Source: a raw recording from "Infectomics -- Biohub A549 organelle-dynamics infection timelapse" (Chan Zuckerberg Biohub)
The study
Live A549 human lung adenocarcinoma cells carrying fluorescent reporters are filmed on Mantis, a combined label-free and light-sheet microscope. The collection follows organelle and cell dynamics during flavivirus infection. With this marker, 45 fields received dengue virus and 9 were uninfected controls.

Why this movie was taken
It is one of the dengue fields (MOI 5), not chosen for what it shows, so it may be uneventful. Left panel: fluorescence. Green is G3BP1, a cytosolic protein that gathers in stress granules; magenta is pAL40, a viral infection reporter. From general knowledge, not the record, such sensors are anchored in the endoplasmic reticulum and move into the nucleus once cut by the viral protease. Right panel: label-free phase of the same field, one plane. 67 frames, 30 min apart, from 5 h to 38 h after infection (taking the archive's time as the first frame); 0.227 µm per pixel. Frame 42 is empty and shown black. Fluorescence is a projection that may not span the full cell depth, at gamma 0.7 and fixed contrast; the brightest parts can saturate. Bleaching, drift and focus are uncorrected. Fields of one well may overlap.

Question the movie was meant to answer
Do the distribution and brightness of G3BP1 and the infection reporter, and the look of the cells in phase, change over time after dengue virus is added, and if so when and in which cells?

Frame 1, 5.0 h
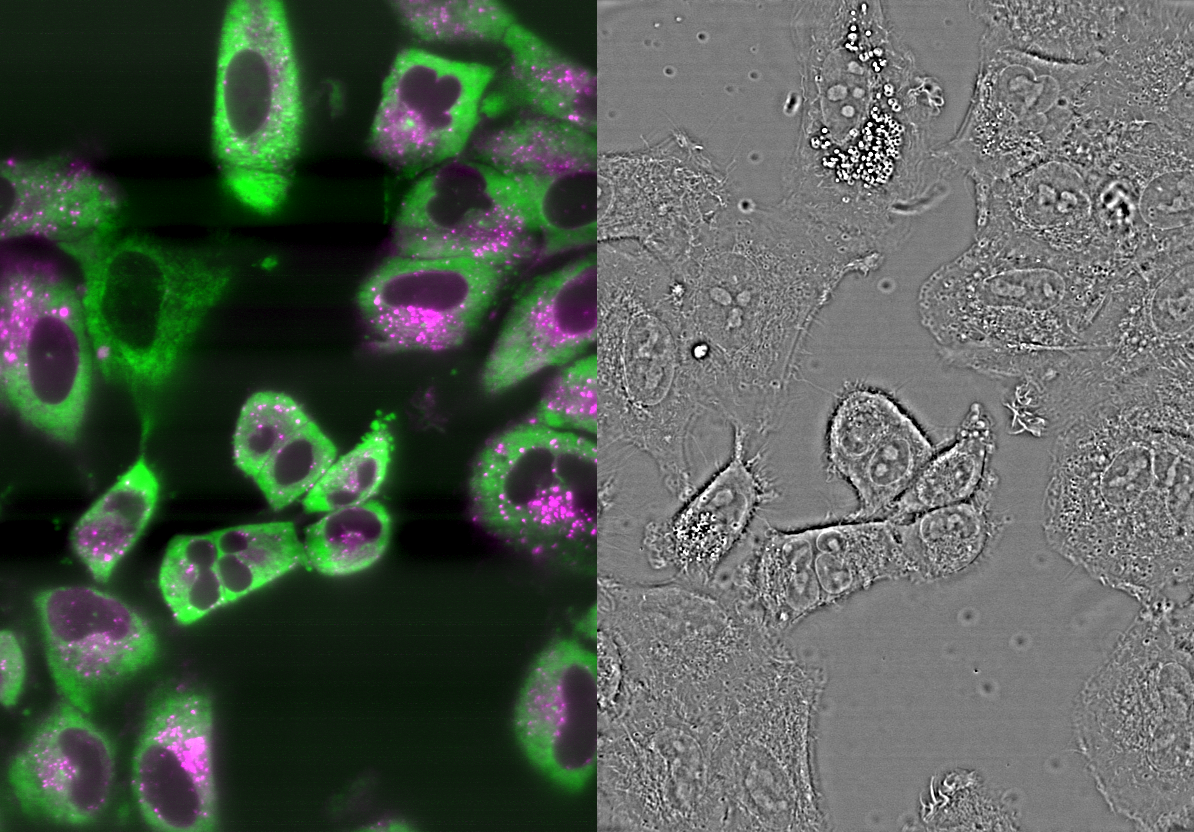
These A549 lung epithelial cells are being watched for two linked events: dengue taking over the endoplasmic reticulum, and the cytosol's stress response to it. Dengue RNA is translated at the ER, where the viral protease cuts the polyprotein. If pAL40 works like similar sensors, the same protease would free it from the ER and let it enter the nucleus, so a brightening nucleus would mark a productively infected cell. G3BP1 binds RNA and normally stays dispersed; when translation initiation stalls, it condenses with untranslated mRNA into stress granules. In other work, flaviviruses often suppress that assembly, so granules may be rare even in infected cells.

At 5 h, the cells look uninfected or too early to tell. G3BP1 fills the cytoplasm smoothly and is excluded from nuclei, with no clear granules. pAL40 sits mostly in perinuclear puncta rather than an ER-like network, probably reporter held in Golgi, lysosomes or aggregates. Most nuclei are dark; a faint haze in a few could be out-of-focus cytoplasmic signal. Phase shows spread cells with intact nuclei and nucleoli, beside a compact island. Two cells, a large one at the top and a small one beside the island, hold refractile granules, possibly lipid droplets or vacuoles, and several cells have lobed or multiple nuclei, so the population already varies and each cell must be its own baseline.

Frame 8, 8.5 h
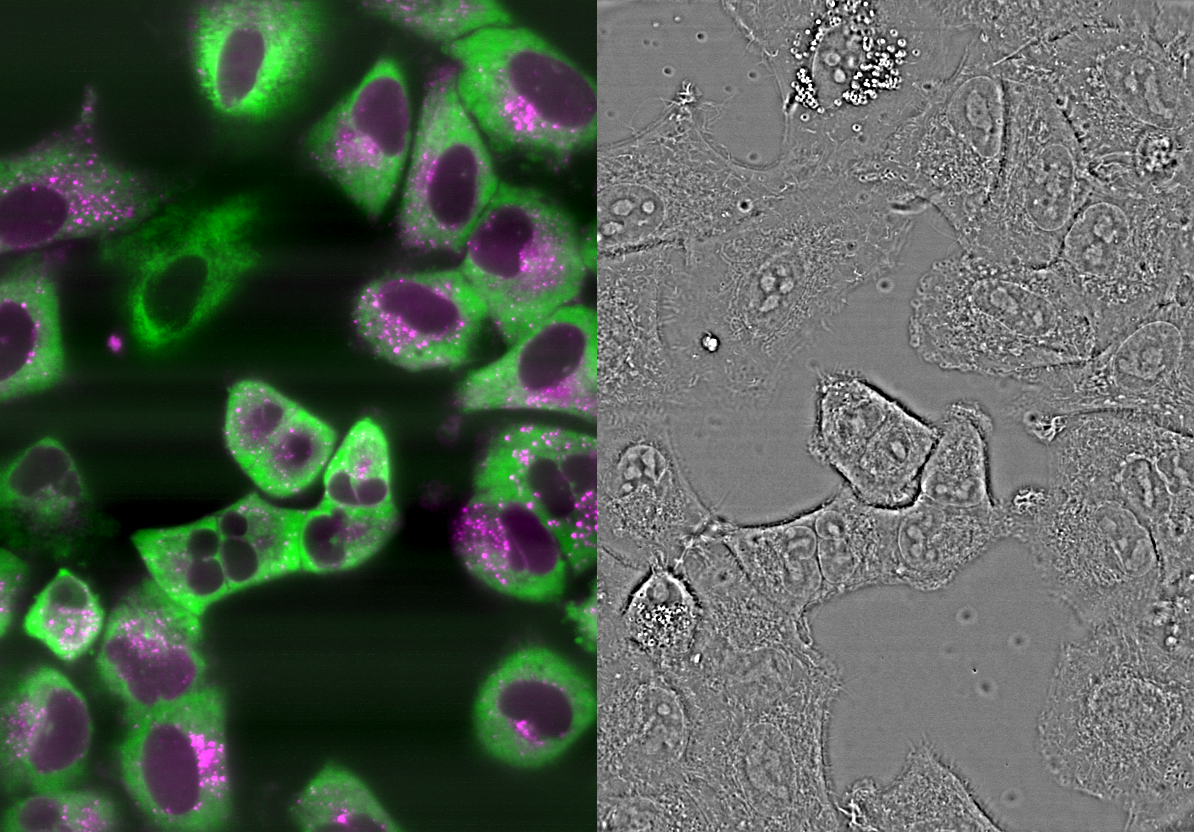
The cells are still moving, spreading and taking up fluid, with no sign yet of viral protease activity or a stress response. G3BP1 stays dispersed in the cytoplasm. The spots that carry both signals, in the island and in the large multinucleate cell, were already there at 5 h and may be vesicles or autofluorescent lysosomes, so they are weak evidence for stress granules. pAL40 remains perinuclear, and the faint nuclear haze shows no sustained rise. The dim G3BP1 cell lacks both haze and obvious pAL40 puncta, so the haze is probably baseline reporter signal, and that cell might not report infection.

The same dim cell briefly held large G3BP1-free vacuoles at its edge at 5.5 h, shrinking by 6 h and gone by 7 h, consistent with macropinocytosis. The lobed nucleus in the upper group became smoothly oval, so nuclear shape is a poor infection marker here. The island cells drew together and joined their neighbours, while the granular cell beside them retracted into a compact body, for unknown reasons.

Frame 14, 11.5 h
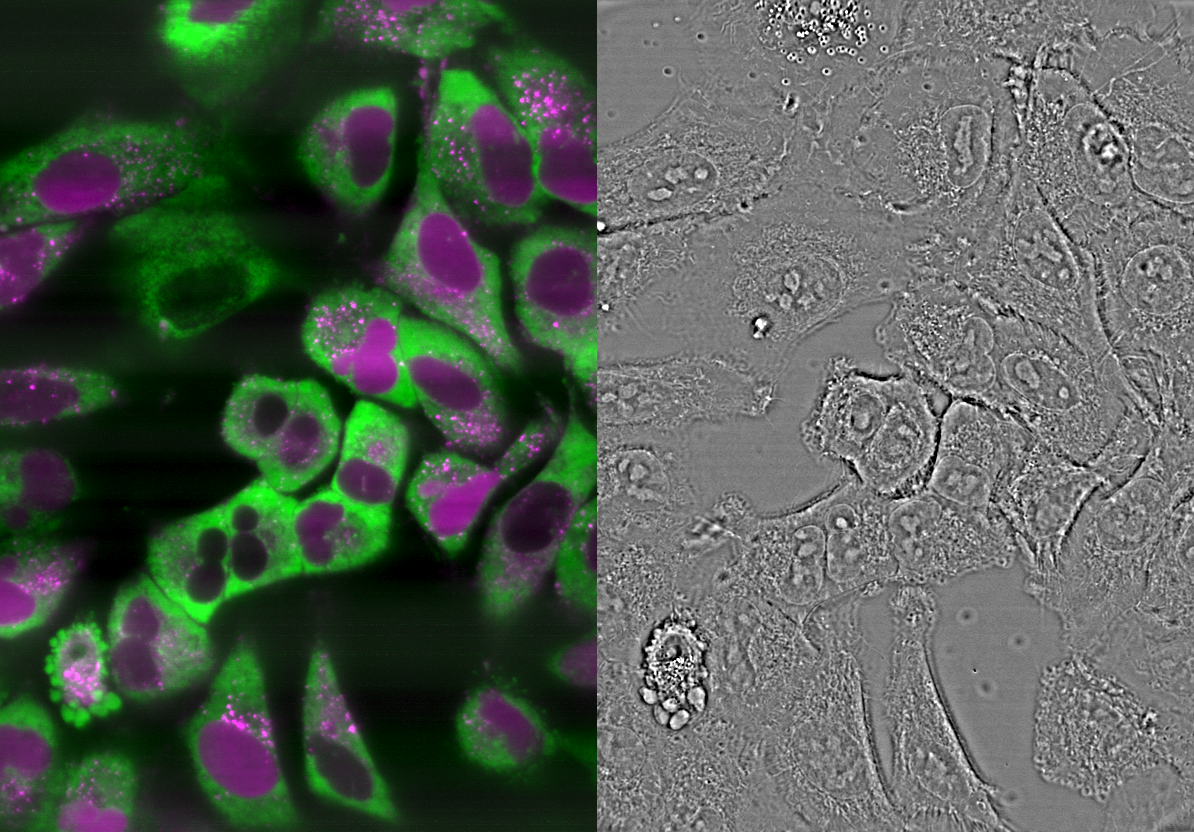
Viral protease is probably now active in many of these cells. From about 10 h nuclear pAL40 climbs steadily, as expected if cut reporter leaves the ER and enters the nucleus: the typical nucleus held about half the signal of its surrounding cytoplasm at 5 h, equals it at 10.5 h and exceeds it by 11.5 h. The strongest rises are in the puncta-rich cell that crawled out of the right-hand group past the island, and in the slender cell beside that island. The dim cell and several island nuclei stay dark, arguing against a field-wide brightness change, although the dim cell may carry too little reporter to respond. Productive infection therefore appears uneven.

G3BP1 stays dispersed even in cells with bright nuclei, so translation has not stalled enough to assemble visible granules, or the virus is suppressing them.

The cell cycle continues: a cell right of the gap and another at the left edge rounded at 9 h with central chromosome plates, and the first was two daughters by 9.5 h. The compact granular cell now blebs heavily, but its earlier retraction leaves infection unproven as the cause. The island doublet's blebbing at 10 h largely subsided by 11 h, so blebbing alone does not mean death.

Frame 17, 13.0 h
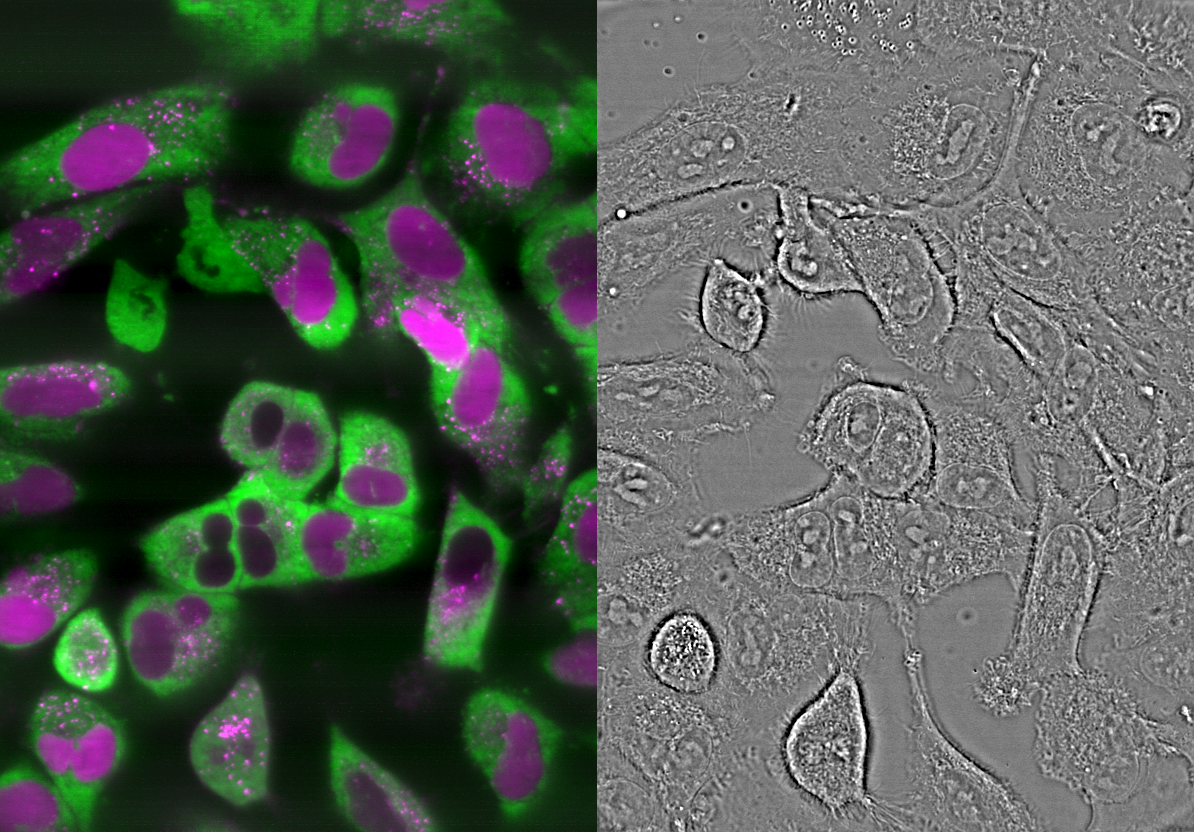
Infection and cell division are running side by side. The cell that spent this interval crawling from the island to the upper group now has the brightest nuclear pAL40, climbing most after 12 h, as expected if protease keeps releasing reporter; its compaction may add to the signal. The elongated cell to the island's right keeps dense cytoplasmic pAL40 beside a dark nucleus, so a dark nucleus need not mean missing reporter.

The dim cell divides: by 12.5 h G3BP1 pervades it without nuclear exclusion, as when the envelope breaks down, and at 13 h two small daughters surround G3BP1-poor chromatin. Below the island, a cell with a bright nucleus suddenly rounds up and its pAL40 disperses, probably also mitotic entry, so this loss need not mean falling protease activity.

G3BP1 still forms no clear granules. The compact granular cell smoothed at 12 h, blebbed again, then smoothed by 13 h. Such reversible blebbing suggests active cortical contraction rather than death.

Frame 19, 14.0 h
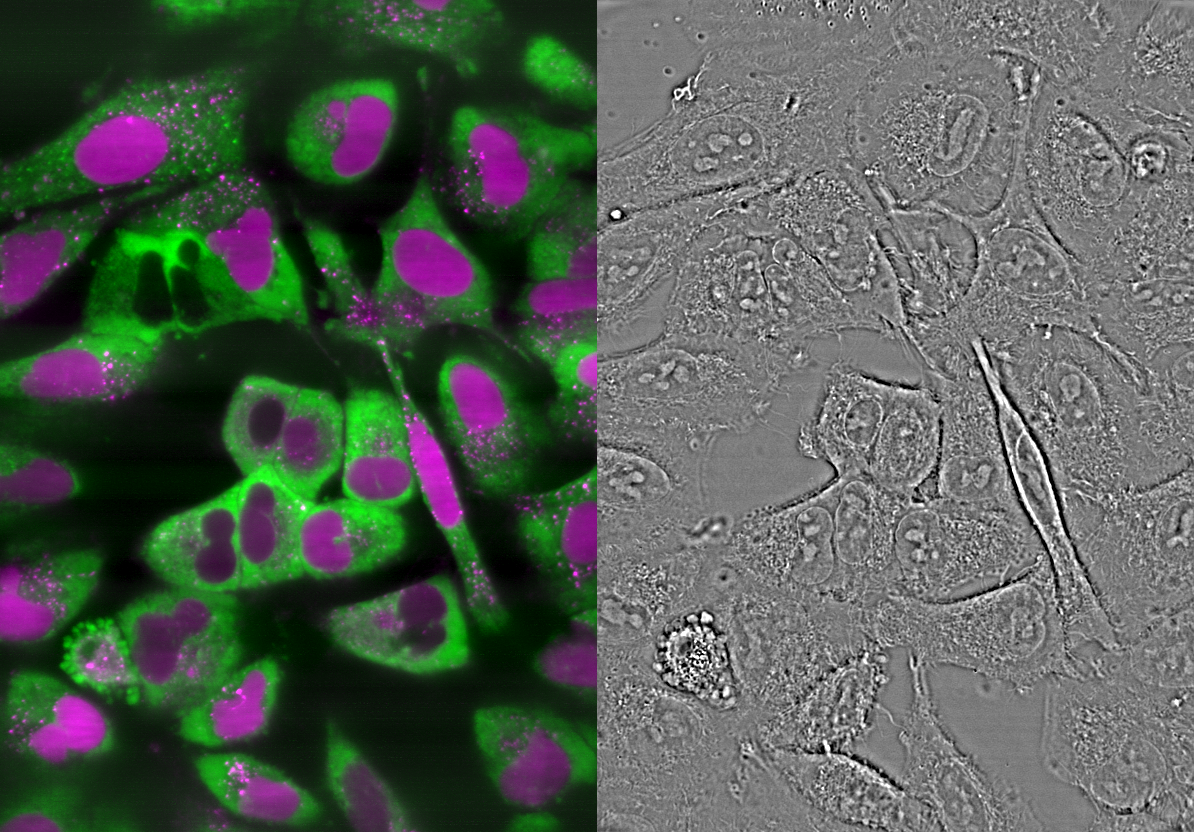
Mitosis has just shown that the nuclear pAL40 is a mobile pool. The rounded cell below the island was two small blebbing daughters by 13.5 h, with little nuclear signal. By 14 h both had flattened and regained bright nuclei. This confirms mitotic entry: reporter probably scattered when the envelope broke down and was re-imported as it reformed, so the daughters inherit the signal without needing new cleavage. The dim cell's daughters also respread and again exclude G3BP1, but their nuclei stay dark, so division alone does not fill a nucleus with reporter.

The brightest cell crawls back toward the island, squeezing itself and its nucleus into a spindle. Its nuclear signal eases as it thins, supporting the idea that compaction inflated the peak. The elongated cell beside the island contracts, then respreads, with its nucleus still dim. Two island nuclei may be starting to brighten.

The granular cell blebs again, and G3BP1 fills its blebs as cytosol would; no clear stress granules form.

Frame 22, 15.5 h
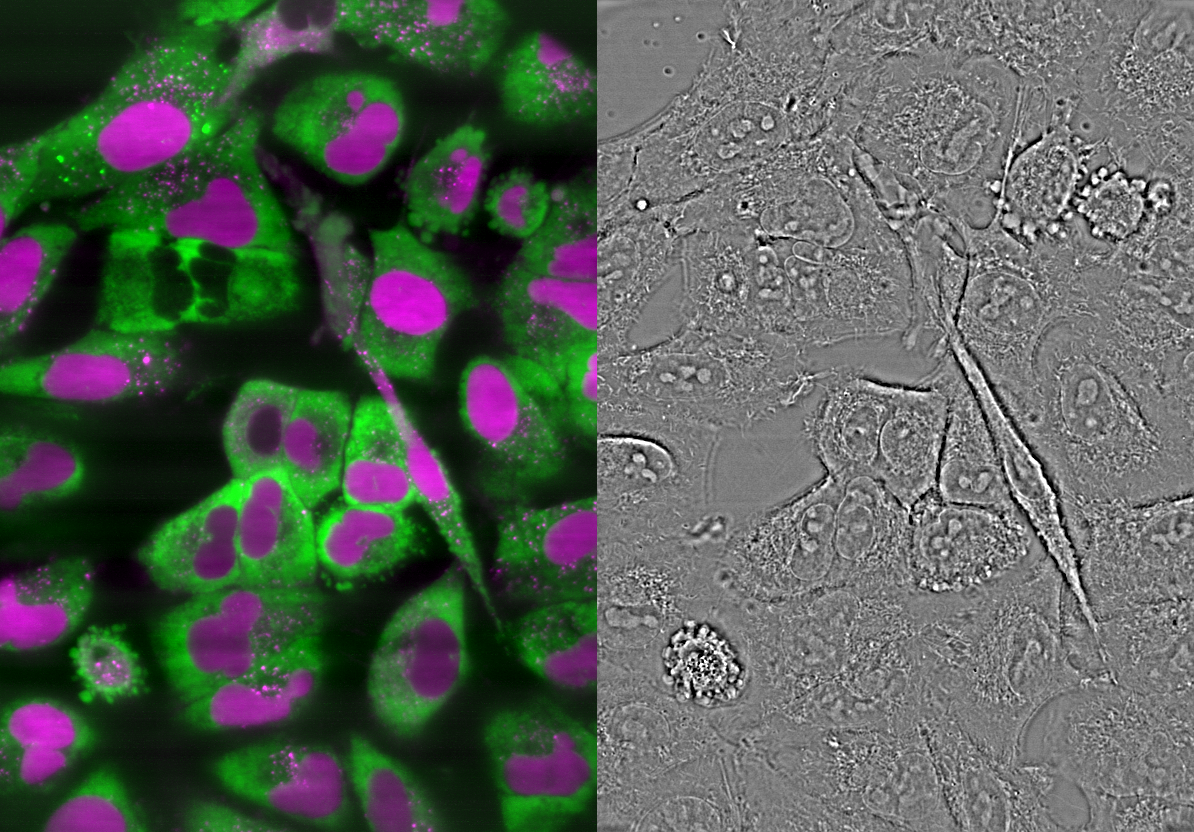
One infected cell now assembles the first convincing G3BP1 granules. In the large upper cell with a bright pAL40 nucleus, compact G3BP1 bodies appear on both sides of the nucleus by 14.5 h, gather on one side at 15 h, and are fewer but still present at 15.5 h. They look like stress granules, perhaps triggered by viral RNA sensing, but without a marker for stalled mRNA that remains a guess. Neighbours with bright nuclei form none.

The thin spindle cell suddenly shows diffuse pAL40 through its cytoplasm at 15.5 h while its nucleus stays outlined. Squeezing has probably ruptured the nuclear envelope and let reporter leak out, although fresh release or an overlapping neighbour could contribute.

The upper right cell rounds up by 15 h, scattering its pAL40, and is two blebbing daughters refilling their nuclei by 15.5 h, repeating the earlier mitotic cycle. The right-hand island cell contracts and blebs as its nucleus brightens, so concentration may add to new cleavage. The elongated cell's nucleus also begins to fill.

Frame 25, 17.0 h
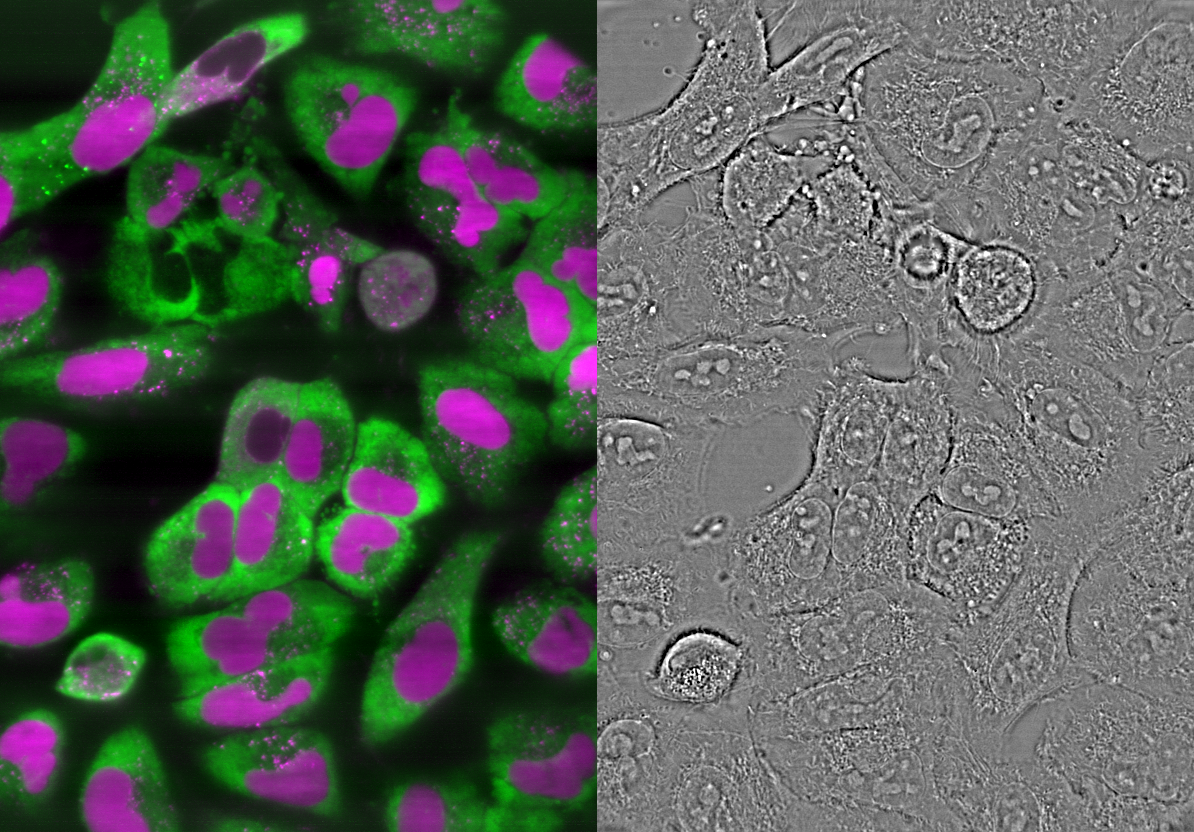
Protease cutting is now showing up as a transfer of reporter. The elongated cell beside the island loses diffuse cytoplasmic pAL40 while its nucleus fills, with no mitosis to explain the shift. An island cell and a cell in the upper group keep dense cytoplasmic pAL40 around dark nuclei, so they are probably uninfected or at an earlier stage.

The spindle cell recoiled to its upper end by 16 h, probably after its front lost adhesion. Its nucleus is now small and intensely bright and its cytoplasm mostly cleared, consistent with envelope repair and re-import, although a shrunken nucleus could also mean early death.

Infected cells keep dividing. The cell above the dim pair is rounded with scattered pAL40 at 16.5 h and is two daughters by 17 h, while a bright neighbour to its right has just rounded up.

In the large upper cell, small scattered G3BP1 spots persist at 17 h, so its response is lasting hours. The granular cell has smoothed again.

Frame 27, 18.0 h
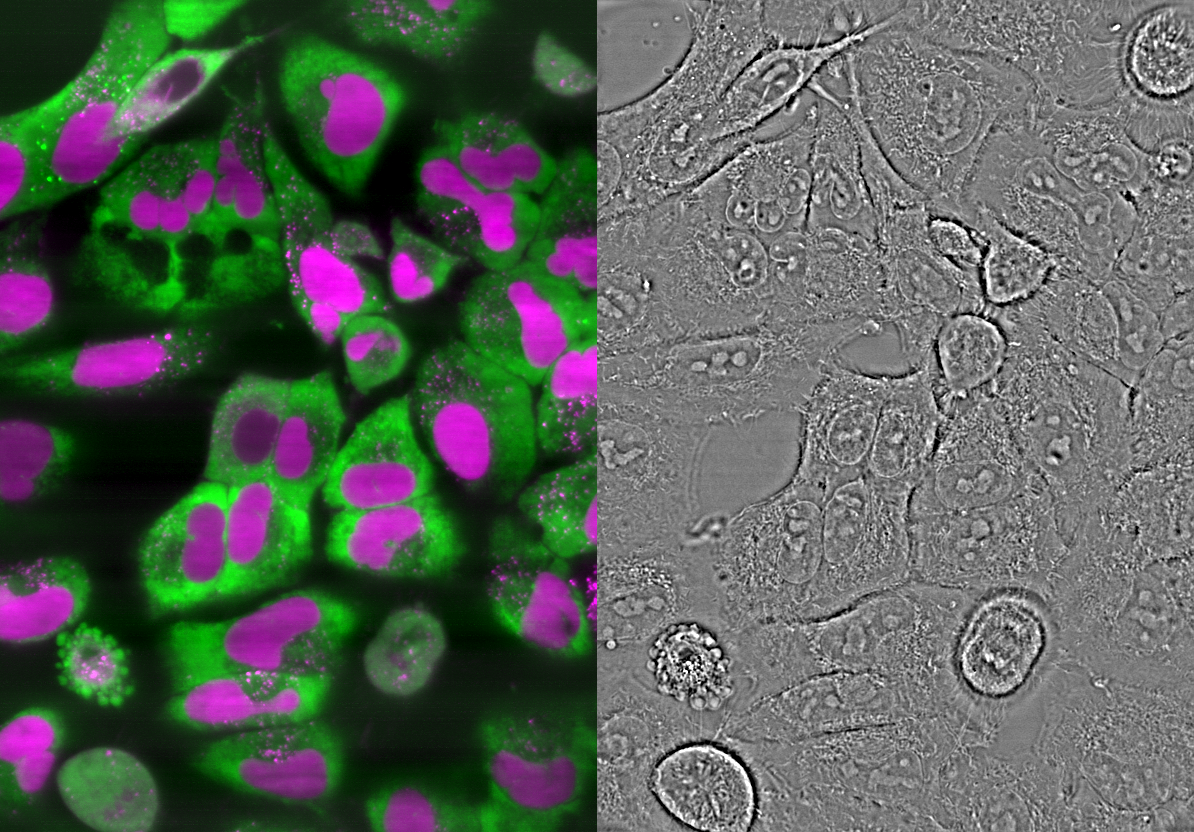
Infected cells keep entering mitosis, now in a small burst. Three cells with bright pAL40 nuclei at 17.5 h (below the island, at the lower left and at the upper right) are rounded with scattered reporter by 18 h. The neighbour that had rounded at 17 h is two daughters refilling their nuclei. Above the dim pair, the new daughters refill too, but one or both form several nuclear lobes, perhaps because chromosomes segregated unevenly. At this stage dengue is evidently not blocking division here.

The former spindle cell respreads and its nucleus expands while staying bright, so the early death I raised at 17 h is unlikely; an extra nuclear lobe may be left from the squeezing.

In the large upper cell, G3BP1 spots persist; other cells remain smooth. The island and upper cells with dense cytoplasmic pAL40 still have dark nuclei, without clear cleavage. The granular cell has resumed blebbing.

